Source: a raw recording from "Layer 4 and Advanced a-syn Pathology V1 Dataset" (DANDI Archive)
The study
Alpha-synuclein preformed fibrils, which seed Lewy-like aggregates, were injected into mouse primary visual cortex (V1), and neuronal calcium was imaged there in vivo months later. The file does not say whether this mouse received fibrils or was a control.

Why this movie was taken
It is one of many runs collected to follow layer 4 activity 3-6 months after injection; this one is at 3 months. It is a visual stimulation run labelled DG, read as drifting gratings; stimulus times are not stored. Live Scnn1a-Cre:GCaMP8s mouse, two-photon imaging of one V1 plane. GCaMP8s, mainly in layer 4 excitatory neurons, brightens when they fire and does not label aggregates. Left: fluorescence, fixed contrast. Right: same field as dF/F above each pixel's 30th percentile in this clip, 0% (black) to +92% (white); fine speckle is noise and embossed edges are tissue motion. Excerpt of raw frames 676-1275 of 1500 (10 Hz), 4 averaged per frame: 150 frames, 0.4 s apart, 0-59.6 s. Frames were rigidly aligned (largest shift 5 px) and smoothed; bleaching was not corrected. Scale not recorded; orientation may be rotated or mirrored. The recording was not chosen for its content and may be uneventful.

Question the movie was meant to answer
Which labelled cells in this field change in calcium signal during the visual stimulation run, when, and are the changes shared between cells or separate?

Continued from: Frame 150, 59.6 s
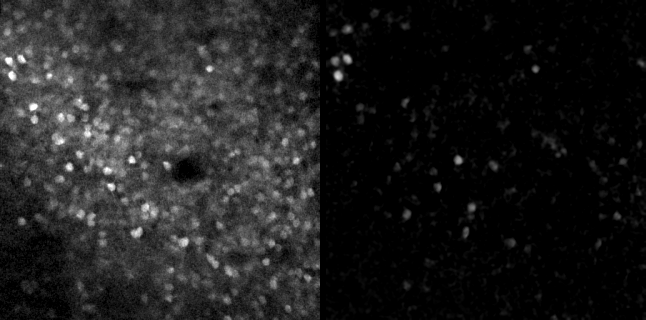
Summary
Layer 4 excitatory neurons turn thalamic and recurrent input into spikes, inhibition limits how many join, and GCaMP8s reports the calcium each bout admits. Here, small, changing sets of neurons fired while most labelled somata stayed near baseline. At 0.0 s three separated somata were strong. By 10-15 s firing had moved through the upper-left cluster, with a lower-left trio joining briefly at 13.2 s. Several distant neurons overlapped at 22-24 s, then stopped one by one, though a slight change of imaging plane from 20.8 to about 30 s makes the number of cells involved uncertain. A left-side neuron was active from about 31 to 41 s. A soma left of the vessel dominated at 43-48 s. On the right, two neurons fired at 49.6-50.8 s, two neighbours took over at 51.2 s, the first two fired again at 53.6 s, and all were weak by 56.0 s. Three adjacent upper-left edge somata were active at 58.8-59.6 s. Bouts lasting seconds probably reflect repeated spiking. The haze rose by about a tenth roughly every 4 s across the field, without matching shifts or defocus. Four of five other runs examined showed a similar rhythm, so it is probably neuropil following the stimulus cycle.

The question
The movie answers this partly. It shows which cells change and when: for example, the vessel-side soma at 0.0 s, upper-left and upper-right somata at 11.6 s, the left-side neuron at 31.2 s, the soma left of the vessel at 44.4 s, and the edge trio at 59.6 s. Most somatic changes are separate, with staggered onsets and opposite trends between neighbours. Some small groups share onsets (13.2, 33.2 and 51.2 s), usually with different endings. The clearest shared signal is the 4 s haze rhythm; 58 clear somatic onsets outside 20-26 s showed no detectable preferred time within it. Weak rises that follow the haze are unreliable. Without stimulus times, neither tuning nor the visual origin of any bout can be established, and pathology cannot be assessed.

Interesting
Neighbouring neurons often trade activity (5.6, 15.2 and 37.2 s), most clearly on the right, where two pairs alternate at 50-54 s. This could reflect different tuning among intermingled cells, or local competition through inhibition. The handovers are fairly clear, their cause is not. Compare trial-averaged tuning with lagged correlations, then perturb inhibitory cells.

Grouped neurons more often share a start than an end (13.2-15.2, 33.2-34.8 and 45.2-49.2 s). Common drive followed by cell-specific adaptation or inhibition could explain this; confidence is low because the groups are few and picked by eye. Test onset and offset synchrony against time-shuffled traces, using logged gratings.

The haze keeps a 4 s beat that the somata do not visibly share. Neuropil pools many processes and, in layer 2/3, responds to gratings more reliably than single cells [PMC5519560], whereas each soma may answer only some gratings. The rhythm is well supported; its visual origin is inferred, and stray stimulus light is not fully excluded. Align the signal to logged stimulus times, and compare runs with a blank screen.

